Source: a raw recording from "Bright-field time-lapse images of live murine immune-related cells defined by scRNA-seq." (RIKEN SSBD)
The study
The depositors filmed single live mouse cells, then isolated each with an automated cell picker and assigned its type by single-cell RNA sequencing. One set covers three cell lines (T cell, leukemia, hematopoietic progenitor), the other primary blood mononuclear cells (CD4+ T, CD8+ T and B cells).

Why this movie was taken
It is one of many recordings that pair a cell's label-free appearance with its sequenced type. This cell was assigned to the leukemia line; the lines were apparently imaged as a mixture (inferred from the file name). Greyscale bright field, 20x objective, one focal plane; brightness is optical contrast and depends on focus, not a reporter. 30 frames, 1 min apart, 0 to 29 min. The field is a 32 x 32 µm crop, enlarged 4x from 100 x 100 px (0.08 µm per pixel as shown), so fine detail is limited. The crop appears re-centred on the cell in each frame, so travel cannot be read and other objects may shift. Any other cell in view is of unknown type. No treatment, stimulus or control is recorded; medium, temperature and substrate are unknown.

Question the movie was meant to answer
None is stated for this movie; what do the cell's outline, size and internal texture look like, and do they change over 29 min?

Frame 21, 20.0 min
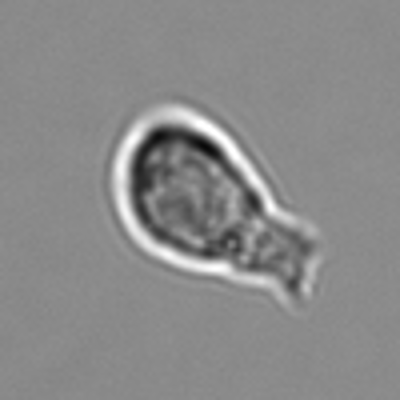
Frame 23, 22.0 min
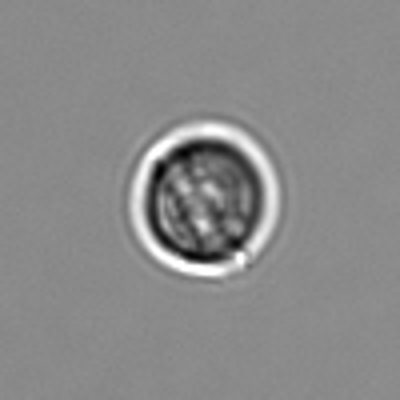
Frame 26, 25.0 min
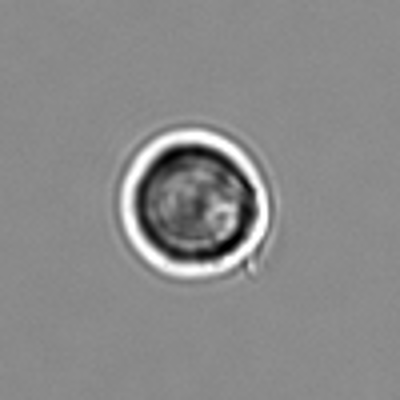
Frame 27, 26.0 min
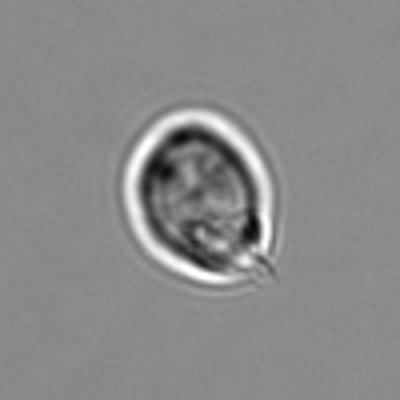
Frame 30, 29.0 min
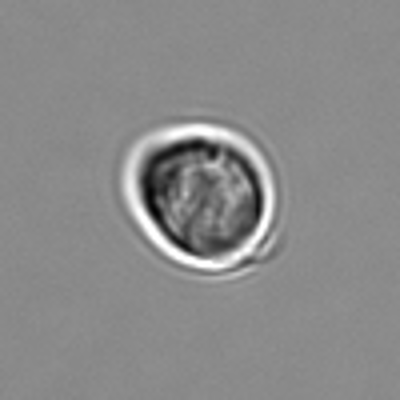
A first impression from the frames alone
A small rim defect persists through rounding and may seed the next front. Frames show: after the neck collapses, a bright nodule interrupts the rim at 22 min. A nick lies at the edge of the lobe at 23 min, a rim break at the end of the internal band at 24 min, a tuft at 25 min, fine strands at the tapered pole at 26 min and a forked strand at 27 min. All lie within one sector of the outline. Inference: the lasting polarity may be carried by a physical remnant, such as gathered membrane, residual actin or a weak cortical spot, and not by internal organelle position alone. The marks shift by tens of degrees, so identity between frames is unproven.

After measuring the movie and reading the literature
Leukemia cell regrows its front near one side
One mouse leukemia cell rounded up and then pushed out thin strands on roughly the same side, but the small surface marks in between vanished in one picture and moved in others, so nothing shows that a lasting mark told the cell where to regrow.

The link the first reader proposed, from a lasting rim defect to the next front, could not be shown. The automatic prediction test came out no better than chance, though its tip measure confuses front and rear, and no label or faster imaging exists. Everything below on the window concerns one cell and one rounding episode.

Four of six frames carry clear external marks: a nodule at 22 min, a tuft at 25, strands at 26 and a forked strand at 27, all stronger than anything in two rounded control cells once three frames with single-pixel dots are set aside. The nick at 23 min is visible but no stronger than rim irregularities in the controls. At 24 min, when the cell is roundest, the outer rim is continuous, and only the inner dark ring is broken by an internal band. The reader's own refuting condition is therefore met at this resolution. Positions also step by up to 52 degrees, so identity is not shown.

The marks share a broad sector, but not detectably more than marks elsewhere in the same cell (p = 0.08 to 0.22). The front tends to stay near its last position throughout the movie: 24 degrees per step against 47 shuffled by eye, not blind, and 45 against 60 automatically (p = 0.013; 48 against 65 outside this window). Steps across markless frames are not larger, although there are only three or four gaps. Fronts followed a markless frame at 2, 7 and 25 min. A visible defect is thus not needed in this cell.

Other cells give a mixed answer. Similar tufts or strands occur in 3 of 3 other leukemia movies and 0 of 2 rounded controls, but plain rim nicks occur in both controls. Automatic persistence was significant in one of the three leukemia movies; in the other two the rear knob disturbs the detector. In plate7_12 the cell became nearly round without a strong mark, and its front reappeared roughly 135 degrees away. This single event is what a seed would predict when lost, and it shows that direction is not always kept.

My explanation, inferred and not tested, is that the marks are short-lived ruffles or filopodia of a front whose polarity is held elsewhere in the cell. The nearest paper opened, PMC7877599, describes positional memory of about 20 s and axis memory of about 2 min in amoeboid cells. Only the idea of a visible remnant would be new, and it remains unproven. Enlargement and re-centring cannot create strands beyond the halo; one focal plane could hide a remnant. The record is silent.

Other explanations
(1) One physical remnant persists and seeds the next front (10%). For: visible marks in 5 of 6 frames, one broad sector; the plate7_12 cell lost its direction after a nearly smooth rounding (1 event). Against: outer rim continuous at 24 min, steps up to 52 deg, three fronts following markless frames. (2) A remnant is carried round by rolling of the cell body (8%). For: interior rotation +34 then -14 deg at 27-28 min has the signs of the mark steps (+44, -37). Against: of those two only the second correlation, 0.51, exceeds the 95% chance level of 0.47 (the first is 0.45), and over 22-26 min it is 0.20-0.36. (3) Rear retraction fibres instead of a front (7%). For: re-centred crops hide travel, and a sister cell trails fibres from its knob. Against: the marks resemble the thin pole opposite the knob. (4) Optical or processing cause (10%): a fold or focus change at the edge could give the 23-min nick and the 24-min inner gap; it cannot easily give strands beyond the halo at 25-27 min. Enlargement from 0.32 um pixels limits shape, not presence. Re-centring shifts but does not rotate the crop, so it cannot make the marks. No averaging was done, and no duplicate frames were flagged.

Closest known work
Nearest: PMC7877599 (opened at passages). Dictyostelium keeps a memory of the last pseudopod position for about 20 s (SCAR/WAVE) and of the polarity axis for about 2 min (myosin at the rear); similar types reported in neutrophils, stem cells and a chytrid. Same: new fronts favour the old front. Differs: other cells, seconds-scale, no visible surface remnant. Left as new: only an unproven possibility of a visible remnant in a mouse leukemia cell. PMC10553818 (opened at passages): HL-60 cells favour frontward stimuli and their backs are relatively insensitive; it cites Prentice-Mott 2016 (not opened). PMC7010256 (opened at passages): CLL cells spontaneously form a leading edge and uropod; no memory test in those passages. PMC8595366 and PMC5532237: search abstracts only.

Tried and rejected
Mark to next tip, other movies: better than shuffled in 11_5 (65 v 84, p = 0.011) and the T cell (69 v 86, p = 0.025), but there tip-to-tip is closer still (44, 49), so the mark adds nothing visible; not in 5_32, 7_12 or the progenitor. Lag analysis of the first detector, main: lag 1 56 v 65, p = 0.08, lags 2-8 none; that detector picks noise in markless frames. It did find lag-1 persistence in 5_32, 7_12 and the T cell (p = 0.007, 0.022, 0.005), and for 7_12 this disagrees with a check. My eye annotation omitted frames 9, 12 and 13 as having no front; the detector puts marks in 12 and 13 at 72 and 90 deg (strength 40, 36), opposite the next front at about 245, which counts against both persistence and seeding. The 24-to-26 gap is 6 deg by lobe angle but 46 by nick. Neighbour sector masked in frames 1, 3 and 4. I earlier said that no rounding occurred in the other leukemia movies; frame 4 of 7_12 is one.

